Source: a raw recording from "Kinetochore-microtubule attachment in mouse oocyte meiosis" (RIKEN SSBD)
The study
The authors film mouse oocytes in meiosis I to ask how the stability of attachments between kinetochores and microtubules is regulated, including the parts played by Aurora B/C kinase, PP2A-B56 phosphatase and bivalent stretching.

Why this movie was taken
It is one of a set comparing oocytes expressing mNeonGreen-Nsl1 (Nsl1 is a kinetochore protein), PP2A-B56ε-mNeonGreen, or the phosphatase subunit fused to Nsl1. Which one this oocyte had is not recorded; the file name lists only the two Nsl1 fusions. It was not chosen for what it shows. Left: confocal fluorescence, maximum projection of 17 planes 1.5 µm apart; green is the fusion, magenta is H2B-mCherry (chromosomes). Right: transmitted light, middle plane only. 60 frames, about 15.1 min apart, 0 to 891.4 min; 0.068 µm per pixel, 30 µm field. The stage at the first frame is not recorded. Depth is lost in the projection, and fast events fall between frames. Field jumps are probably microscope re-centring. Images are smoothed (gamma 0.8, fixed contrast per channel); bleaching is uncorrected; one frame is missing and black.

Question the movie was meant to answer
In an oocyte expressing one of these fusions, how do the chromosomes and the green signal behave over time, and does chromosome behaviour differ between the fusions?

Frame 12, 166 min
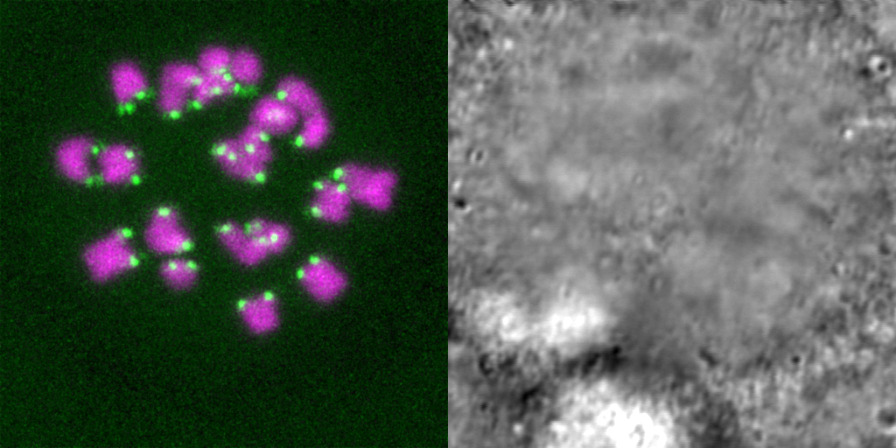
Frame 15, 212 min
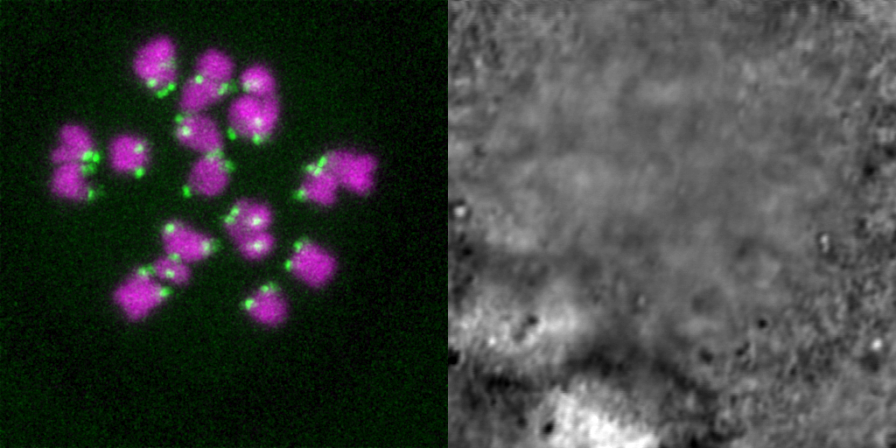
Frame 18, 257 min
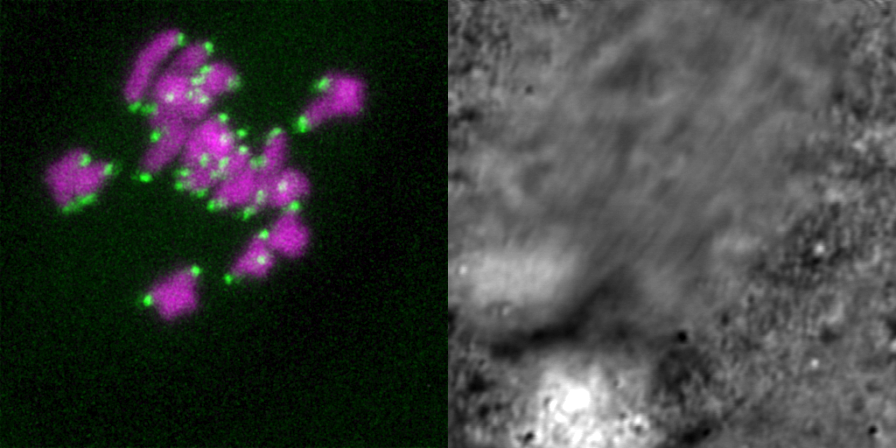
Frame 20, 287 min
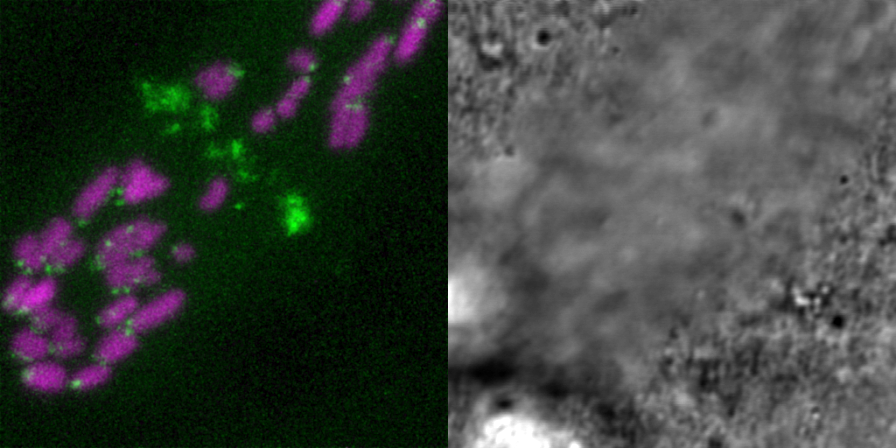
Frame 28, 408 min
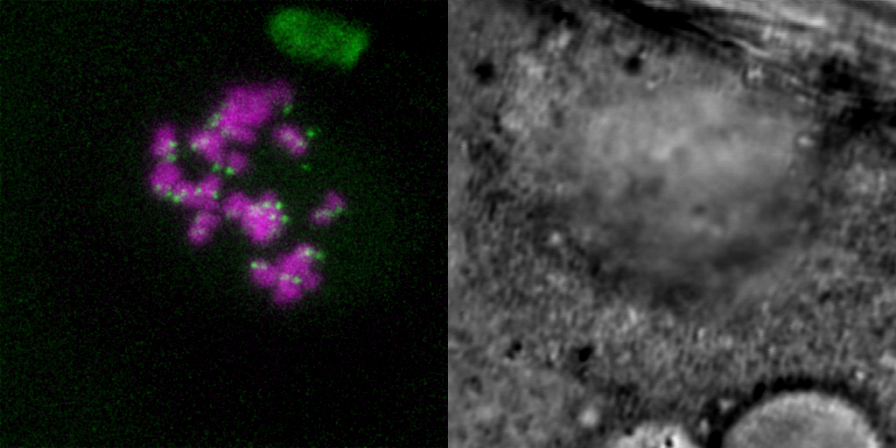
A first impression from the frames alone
The kinetochore fusion gathers in chromatin-free midzone clumps at anaphase I. Seen: at 272 min the fusion is mainly in discrete foci on stretched bivalents. By 287 min irregular clumps lie between the groups with no chromatin in them, while kinetochore foci are dimmer. At 302 min the clumps are brighter and more compact, in a row across the division axis. Known: Nsl1 belongs to the Mis12 complex, a kinetochore component, and PP2A-B56 acts at the anaphase midzone in other cells. Inference: the move resembles that of chromosomal passenger proteins, so the phosphatase part may direct it, or surplus released protein may stick to antiparallel microtubules. The notes report midzone clumps in two of three other oocytes from the same day, which makes the behaviour repeatable and possibly construct-dependent.

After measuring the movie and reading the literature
Tagged kinetochore protein gathers at egg's division midzone
In three of four filmed mouse eggs, a green-tagged protein that marks the chromosomes' attachment sites appeared within one 15-minute frame as DNA-free patches beside or between the separating chromosome groups, and a single compact green body was seen there later; which part of the tagged protein takes it there was not tested.

The cause of this behaviour could not be tested: microtubules were not labelled, the constructs are blinded, and there is no matched control.

What is seen. In a mouse oocyte completing meiosis I, the green fusion sits in foci on stretched bivalents at 272 min. One frame later, irregular patches without histone signal lie in a row between the separating groups. At 302 min they are larger and brighter, the off-chromatin sum rising from 345,953 to 557,413. Patches of this kind appear in 3 of 4 oocytes, each within one 15-minute frame. L22 then has a single, often ring-like body, and L27 a compact one on the very next frame. In L25 an oval near the cortex is seen later, after a gap out of view. L8 shows no patches, but this is a weak negative: its spindle may tilt out of the z range, the midzone soon leaves the field, and small green bodies appear later at the edge. Projection could shape the apparent row or ring, but not create histone-free signal at the same stage in three oocytes.

What is inferred. The forms resemble midzone and midbody proteins in mouse oocytes: PRC1 at the anaphase I midzone and MKLP1-GFP from midzone to midbody. I therefore favour recruitment to the central spindle and then the midbody.

The first reader proposed a move from kinetochores like that of passenger proteins. This is only partly supported. Foci dim, but also in L8, without patches. The midzone sum exceeds the earlier kinetochore spot sum in 3 of 3 positives, though not at L25's first patch frame, and the two measures differ; a cytoplasmic source is a hint only.

The phosphatase part is the likeliest guide, at about even odds. PP2A-B56 moves to the central spindle at anaphase I in worm oocytes, the nearest result I opened. L8 separated last, which would fit an Nsl1-only oocyte, but L22, a positive, was also late and well aligned, and n is four. The Nsl1-Ndc80-PRC1 route and non-specific binding of surplus protein remain open; a faint spindle haze in L25 and a faint patch before anaphase in L27 favour the latter.

The source paper could not be opened; its abstract does not mention the signal. What remains new is modest: a Nsl1 or B56-Nsl1 fusion doing this in three mouse oocytes. Unblinding the constructs would be the first test.

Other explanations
1. The Nsl1 part directs it (0.25): Mis12-Ndc80 rides with PRC1, which binds mouse oocyte kinetochores via Ndc80 and gathers at the anaphase I midzone. For: same stage and place. Against: L8 lacks patches, but only if L8 is an Nsl1 fusion. Not tested.
2. Surplus fusion binds dense microtubules or aggregates non-specifically (0.2). For: exogenous expression, irregular clumps, a faint green haze over the spindle region before and during separation in L25 (by eye, not measured), and a faint off-chromatin patch before anaphase in L27 frame 18. Against: bright patches only at anaphase, in 3 of 3 positives.
3. Kinetochore fragments or lagging material (0.03). Against: no H2B, area above that of foci, brightening from frame 20 to 21 in L25.
4. Imaging artefact or debris (0.02). Against: stage-locked in 3 oocytes. Debris may explain the small L8 bodies.
5. Passenger-type transport, the first reader's idea: similar destination only; no passenger protein was imaged, and dimming without patches in L8 (1 of 1) weakens dimming as evidence of a move from kinetochores.

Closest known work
Nearest: PMC7787666 (opened): C. elegans oocytes; B56 subunits and the PP2A scaffold move from chromosomes to the central spindle at anaphase I via BUB-1. Same: phosphatase, meiosis I, timing, destination. Differs: worm, holocentric chromosomes, B56 itself and not a Nsl1 fusion. Left as new: a Nsl1 or B56-Nsl1 fusion doing this in 3 of 4 mouse oocytes, with a later compact body.
PMC7253481 (opened): mouse oocytes; PRC1 at kinetochores via Ndc80, then at the anaphase I midzone. Same organism, stage, place; different protein; passages read do not report Nsl1 moving there.
PMC10654508 (opened): mouse oocytes; MKLP1-GFP at the anaphase I midzone, then a midbody cap and ring that remains between egg and polar body. Similar sequence; different protein.
PMC7108865 (opened): cites Bastos et al. 2014 for KIF4A-PP2A-B56 at the anaphase central spindle; the 2014 paper was not found.
PMC7072534 (opened): review of PP2A-B56 in mouse oocytes; speculates on a role in anaphase I; no midzone localisation in passages read.
PMC5268449 (opened): Kif4 in mouse oocytes, possibly binding Ndc80 and CENP-C; no B56 in passages read.
PMC13336412 (opened): MIS12 in mouse oocytes, binds β-tubulin by its abstract; no midzone or midbody passage found.

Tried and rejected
Automatic off-chromatin totals were contaminated by foci protruding past chromatin and by a low threshold in dark late frames, and the output was truncated; replaced by a minimum blob size and separate spot sums. Kinetochore dimming as evidence of transfer was rejected, because L8 dims without patches. Transmitted light was overlaid to seek a furrow at the patches: not decisive. L8's late green spots could not be identified. Searches for Nsl1/Mis12 or B56 at the mouse oocyte midzone found no report. My first draft said the body lasts for hours and the metaphase spindle is free of signal: both withdrawn. The body or its patches can be followed in view, with gaps, for about 1.7 to 3.3 h (L27 frames 20-27, L22 25-34, L25 20-33), and a faint spindle haze is visible.

